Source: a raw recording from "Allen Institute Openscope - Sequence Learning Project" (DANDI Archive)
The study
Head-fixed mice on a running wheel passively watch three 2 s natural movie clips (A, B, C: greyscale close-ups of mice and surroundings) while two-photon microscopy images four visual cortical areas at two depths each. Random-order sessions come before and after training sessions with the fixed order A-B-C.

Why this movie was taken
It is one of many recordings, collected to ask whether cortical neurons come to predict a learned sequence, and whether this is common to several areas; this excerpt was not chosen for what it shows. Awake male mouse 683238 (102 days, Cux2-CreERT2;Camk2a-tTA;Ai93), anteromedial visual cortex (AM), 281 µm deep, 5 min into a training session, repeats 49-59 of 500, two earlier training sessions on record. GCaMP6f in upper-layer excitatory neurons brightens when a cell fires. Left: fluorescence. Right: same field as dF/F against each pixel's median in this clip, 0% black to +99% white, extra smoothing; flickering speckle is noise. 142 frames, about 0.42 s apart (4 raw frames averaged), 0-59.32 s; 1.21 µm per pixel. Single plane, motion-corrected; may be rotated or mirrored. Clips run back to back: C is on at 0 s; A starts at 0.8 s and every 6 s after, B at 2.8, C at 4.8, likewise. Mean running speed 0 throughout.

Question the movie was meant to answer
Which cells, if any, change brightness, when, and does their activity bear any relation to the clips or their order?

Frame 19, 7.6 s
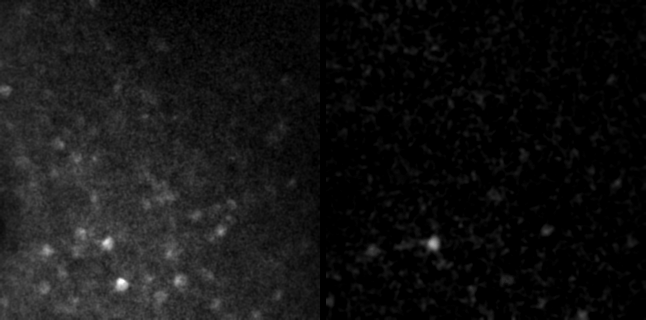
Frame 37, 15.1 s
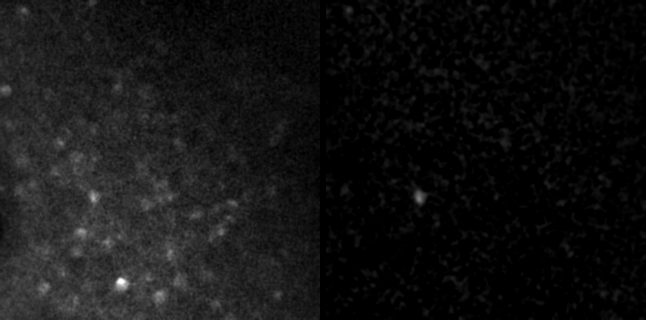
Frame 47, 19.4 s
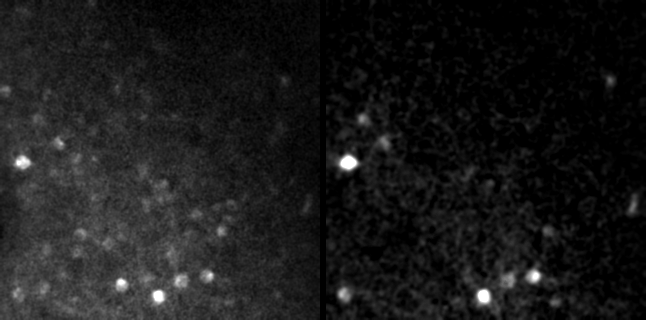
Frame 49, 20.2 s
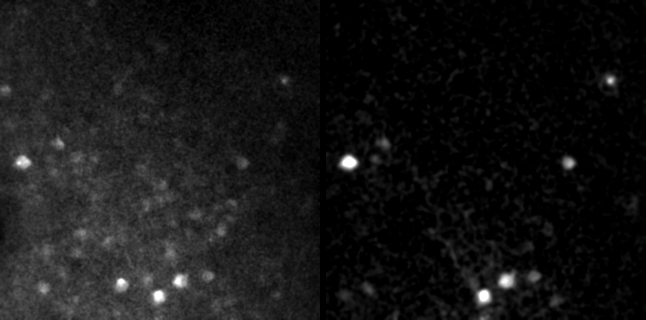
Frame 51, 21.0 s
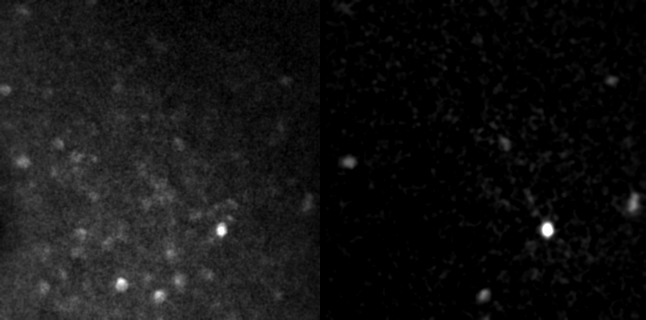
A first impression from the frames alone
A second clip-related neuron: one soma active in six of ten A clips. Seen: the same soma is bright at 1.7, 8.4, 19.4-20.2, 32.0-32.4, 43.3-43.8 and 50.1-50.9 s, all in A or just after it. Signals in B and early C (3.4, 33.2-33.7, 35.3 s) look like decaying remnants. It was not identified as bright in the sampled frames of the other four As. The notes described it piecemeal, and the summary named only a weaker corner cell as A-related. Inference: it is a strong A-preferring candidate, less phase-precise than the B neuron because its latency spans roughly 0.5 to 1.6 s. A's images and A's place after C cannot be separated here.

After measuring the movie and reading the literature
One neuron often fires during clip A
One visual-cortex neuron brightened clearly in six of ten showings of the same two-second film clip and only weakly during the other two clips, but the matching cell did not respond to that clip in minutes sampled one day earlier and six days later, so the link is real in this minute, unstable, and no evidence of prediction.

What goes against the reading comes first. The response was not repeated: the matched cell showed no clear response in ten As of fixed-order training a day earlier or in six As of random order six days later. The decisive test, A after other clips while the cell is active, cannot be run on these excerpts.

The first reader's observation itself holds. In this minute one AM neuron brightened clearly in six of ten As, at 9 to 19 times the noise; a seventh is marginal and three are misses. Ten of eleven sharp rises lie in A. The signal in early B is decay. The exception is a small rise in C.

The merged-soma objection fails. The touching lower cell has another time course and unmixing leaves the A events intact. Neuropil, motion, saturation and frame averaging do not explain them, although clipping distorts peak height and ten of 500 repeats cannot give a session-wide rate.

The activity is locked to the six-second cycle (p = 0.0011; q = 0.009 among 58 ROIs). The control is clean: at six wrong periods the cell's p is at least 0.55, and 0 to 3 ROIs pass 0.05, against 22 at the true period and 0 of 55 in the random-order movie. A coarser test for preference of one whole clip is only p = 0.042, and half-rise latency wanders from 0.3 to 1.3 s. Cycle locking is therefore firmer than A preference.

The match across sessions is good but not perfect: local patches correlate 0.93 and 0.95, and neighbours fired. Silence is ordinary here, since 10 of 30 strongly active cells were active in neither other movie.

The best reading, inferred, is a sparse visual response to something in or near clip A whose gain changes between trials and sessions. Its size tends to follow event onsets in other cells (Spearman 0.70, ten points, uncorrected), but two related measures miss significance. A field-wide bias to A is seen in the main movie but not in the earlier training movie, and in random order A is not distinguishable from B. State, gaze and the image feature are untested.

The nearest opened paper, PMC8397750, describes sparse natural-movie episodes with unstable gain in V1; PMC8397766 describes peaks appearing and vanishing between sessions. What remains new is one AM example. The record reports no cell, and no source paper was found.

A post-hoc lead is the lower neighbour, active around the C-to-A change in five consecutive cycles. The full-length sessions could test it.

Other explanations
1. Chance coincidence helped by picking the cell afterwards: about 12%. For: 3 misses and 1 marginal of 10, about 1 s jitter, whole-clip p only 0.042, 0 of 2 movies. Against: q 0.009 and the wrong-period control.
2. Order-dependent response ('A after C') or learned prediction: about 6%. For: seen only in fixed order. Against: no clear response in 10 fixed-order As the previous day, nor in the random-order As that followed C. Image and position cannot be separated in the main movie; the needed test (active cell, A after other clips) cannot be run on these excerpts.
3. Arousal, gaze or network bursts alone: about 7%. For: co-fluctuation with onsets in other cells. Against: locking to 6 s and not to other periods. Running was zero; pupil and gaze unavailable.
4. Merged touching cell or bleed-through: under 2% as cause.
5. Wrong cross-session match or depth offset, affecting only the non-repeat: local patches correlate 0.93-0.95 and neighbours are active. A few micrometres in depth might reduce signal; not excluded.

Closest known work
Nearest, PMC8397750 (passages opened): V1 L2/3 two-photon, repeated natural movie clips; sparse time-locked episodes with gain unstable over weeks and high trial variability. Same: sparse episode in one part of a movie cycle, variable gain, loss in other sessions. Differs: V1 with GCaMP6s, many cells, weeks, tighter timing (episodes about 0.6 s). What is left as new: only that one AM neuron, with GCaMP6f, in a fixed A-B-C cycle, behaves alike.
PMC8397766 (passages opened): V1 natural-movie responses gain and lose peaks between sessions. Same instability; different area and timescale.
PMC10849505 (passages opened): V1 ABCD sequence training with omission and substitution tests; sparser representations and a bias to predictive stimulus-locked activity. This movie lacks those tests.
PMC10619982 (abstract only): movie-fields, segment selectivity.
PMC9481246 (abstract only): behavioural state contributes to apparent drift.

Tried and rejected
- Merge of two somas as the cause: rejected by factorisation and two-cell unmixing.
- Neuropil contamination: neuropil rises at most 16%, the soma over 100%.
- Motion: no whole-pixel shifts. Saturation: present, but the unsaturated edge agrees.
- Miscalibrated phase test: wrong periods and the random-order movie give few or no hits. The time-reversed trace at 6 s still gives 18, as expected because reversal keeps the period; it is not a null.
- A field-wide A bias: present in the main movie, not repeated in the earlier training movie; dropped as support.
- A check returned no output and was rerun as a check.
- Different-subject movies were not opened because they cannot contain this cell.

